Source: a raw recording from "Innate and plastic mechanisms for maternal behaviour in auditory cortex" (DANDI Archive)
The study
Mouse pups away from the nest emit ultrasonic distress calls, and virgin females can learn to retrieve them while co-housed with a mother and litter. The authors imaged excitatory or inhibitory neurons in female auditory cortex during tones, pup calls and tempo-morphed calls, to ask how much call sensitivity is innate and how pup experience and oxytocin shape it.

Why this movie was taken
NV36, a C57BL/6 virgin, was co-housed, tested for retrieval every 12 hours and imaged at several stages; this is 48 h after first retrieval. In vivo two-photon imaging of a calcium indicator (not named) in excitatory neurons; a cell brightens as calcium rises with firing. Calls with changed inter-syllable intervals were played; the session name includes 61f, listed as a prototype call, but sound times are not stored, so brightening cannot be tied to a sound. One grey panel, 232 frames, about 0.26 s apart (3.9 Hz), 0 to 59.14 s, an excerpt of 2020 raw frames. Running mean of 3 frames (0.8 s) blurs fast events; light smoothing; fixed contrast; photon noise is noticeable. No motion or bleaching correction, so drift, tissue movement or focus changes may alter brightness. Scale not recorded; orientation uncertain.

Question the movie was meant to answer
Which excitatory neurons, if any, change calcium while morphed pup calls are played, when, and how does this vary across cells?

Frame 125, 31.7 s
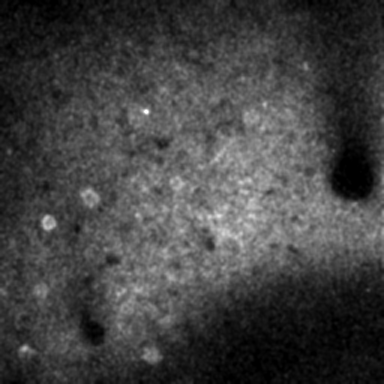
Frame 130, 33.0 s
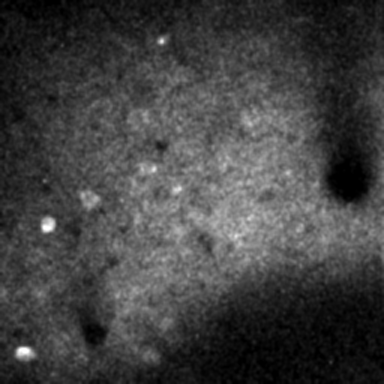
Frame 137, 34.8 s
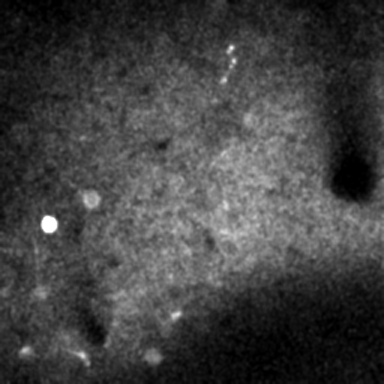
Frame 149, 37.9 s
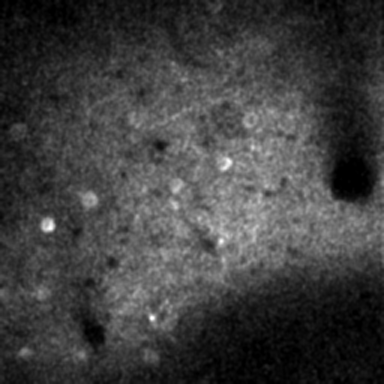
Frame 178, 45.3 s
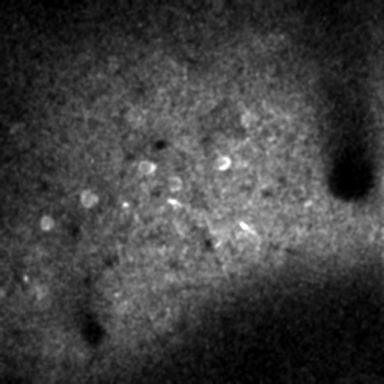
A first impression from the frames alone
Prolonged, repeatedly renewed high calcium in one neuron, off the 10.3 s rhythm. Seen: a faint resting ring becomes bright at 31.5 s, saturates at 34.6 to 36.9 s and again at 38.9 to 40.5 s, and is still a modest filled ring at 45.3 s. Other somata in the movie rise and decay within 1 to 3 s. The steady neighbour shows no matching gain, so depth alone cannot explain it. Inference: persistent firing, a state-related cell, a lasting response to one particular call, or a pathological calcium load from high indicator expression.

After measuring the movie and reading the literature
One neuron's long activity bout during tissue movement
In a mouse hearing pup calls, one hearing-cortex neuron stayed highly active for about 13 seconds in renewed bursts, starting a few seconds after the brain tissue began to move; a change in the animal's behavioural state is the likeliest cause, but this single episode cannot prove it.

The cause of this event cannot be settled from the data available: sound times, behaviour and a calcium-insensitive channel are all missing, and it is one episode in one neuron.

The event itself is real. One excitatory neuron of 30 measured structures sits as a faint ring for half a minute, then rises to at least eight times its surround-subtracted baseline and stays above a quarter of its peak gain for 12.8 s. Rises fall near frames 125, 135, 153 and 167. Signal falls between them with time constants of 1.0 to 2.5 s. A single burst with the slower decay, averaged as in this clip and clipped fourfold, would last 7.7 s, so firing was renewed. Averaging thus cannot make the duration, but it hides fast events, and clipping hides the peaks. The excerpt is 234 of 2020 raw frames, so how often the cell does this is unknown.

Depth change is not the main cause. The steady neighbour is flat, and 400 background patches changed by at most 163 units against 1453. But the first dip, frames 131-134, coincides with the worst focus in the clip, so part of the first apparent renewal is the cell returning to focus.

The first reader did not report that the tissue begins to move at about 27 s. Afterwards 23 of 30 structures are more active and 7 less, and event onsets rise from 0.83 to 2.01 per structure per minute; background patches show no such rise. A change in behavioural state is therefore my leading explanation, at 0.45. Much speaks against a simple movement signal. The neuron starts 4 s late, ignores an earlier jerk, shows no moment-to-moment relation to displacement, and declines while movement continues. In the five other movies, activity does not follow motion significantly. In NV54 the same split gives 18 up and 12 down; in EV86 20 up and 10 down, but with fewer onsets.

Long bouts are also not rare. Runs over 8 s occur in four of five other movies, 19 structures in all, only two tightly tied to motion; one recording with six has almost no movement. A spontaneous burst is thus a serious rival, and a call-driven response remains possible, since two of four rises fall near the rhythmic cell's phase. A sick cell is unlikely, although the signal had not fully returned to baseline.

The source paper could not be opened, and its record mentions nothing of this. The nearest paper I opened reports raised ongoing activity during running in half of auditory-cortex excitatory neurons; another reports prolonged bursts to a learned sound. What is left as new is the setting, not a mechanism.

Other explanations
1. Intrinsic or network burst unrelated to state or sound. For: 6 of 30 ROIs in NV21 have long runs with almost no motion (0.07 px/frame; one of 31.5 s); the bout ends while motion continues. Against: onset falls within seconds of a field-wide rise. About 0.27.
2. Call-driven prolonged response. For: 2 of 4 rises within 4 frames of the rhythmic phase. Against: 2 of 4 mid-cycle; no response at the cycles at frames 9, 47 and 89. Untestable without sound times. About 0.18.
3. Focus shift bringing a brighter cell into view. For: motion present, dip 1 coincides with defocus. Against: eightfold gain in one cell, flat neighbour, random ROIs at or below 163, and still high at frames 164-166 when local similarity is 0.78-0.82. About 0.03 as whole cause; a contributor to dip 1.
4. Pathological calcium load. For: centre/rim ratio 0.80 before and about 1.06 afterwards, signal not fully back to baseline. Against: nucleus-sparing ring before, decays of 1-2.5 s, large recovery. About 0.06.
5. Saturation, splice, averaging or display. Against: no duplicate frames (frame difference 5.2-6.4), fixed contrast, and averaging cannot give 12.8 s. Below 0.01.

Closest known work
Nearest: PMC10499203, passages opened. Two-photon imaging of L2/3 excitatory neurons in mouse auditory cortex; locomotion raises ongoing activity; 335/647 neurons (52%) correlate positively with speed, example R=0.76, 155/647 negatively, mixed within a field. Same: excitatory neurons, area, method, mixed cells, r about 0.7. Differs: running measured, many cells, activity follows speed; ours is one episode with image displacement only, late onset and no moment-to-moment relation. Left as new: only the setting (a newly retrieving virgin) and one well-resolved long bout, with no new mechanism.
PMC13326863, passages opened: subsets of L2/3 CaMKII neurons modulated by spontaneous whisking with body twitches; brief events.
PMC7459331, passages opened: about 5% of L2/3 A1 neurons give prolonged bursts to a trained sound. Same: sparse strong bursting. Differs: reliable and sound-locked.
PMC8387235, passages opened: co-housed virgins, units and photometry; no single-cell long bouts in the passages read.
PMC7318612, abstract only: axial motion artefacts in behaving mice.

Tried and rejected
Slow indicator clearance of one burst: rejected. Three-frame averaging as the source of the duration: rejected. Pure focus artefact: rejected for the plateau, accepted in part for dip 1. Motion producing false detections: not seen in 200 background ROIs. Strict rhythm locking: 2 of 4 rises near phase, 2 not. Duplicate or spliced frames: none. A general rule that long runs follow motion: not supported across movies. Tracking to the 24 h movie: no ring at the expected place. Source paper: could not be opened.

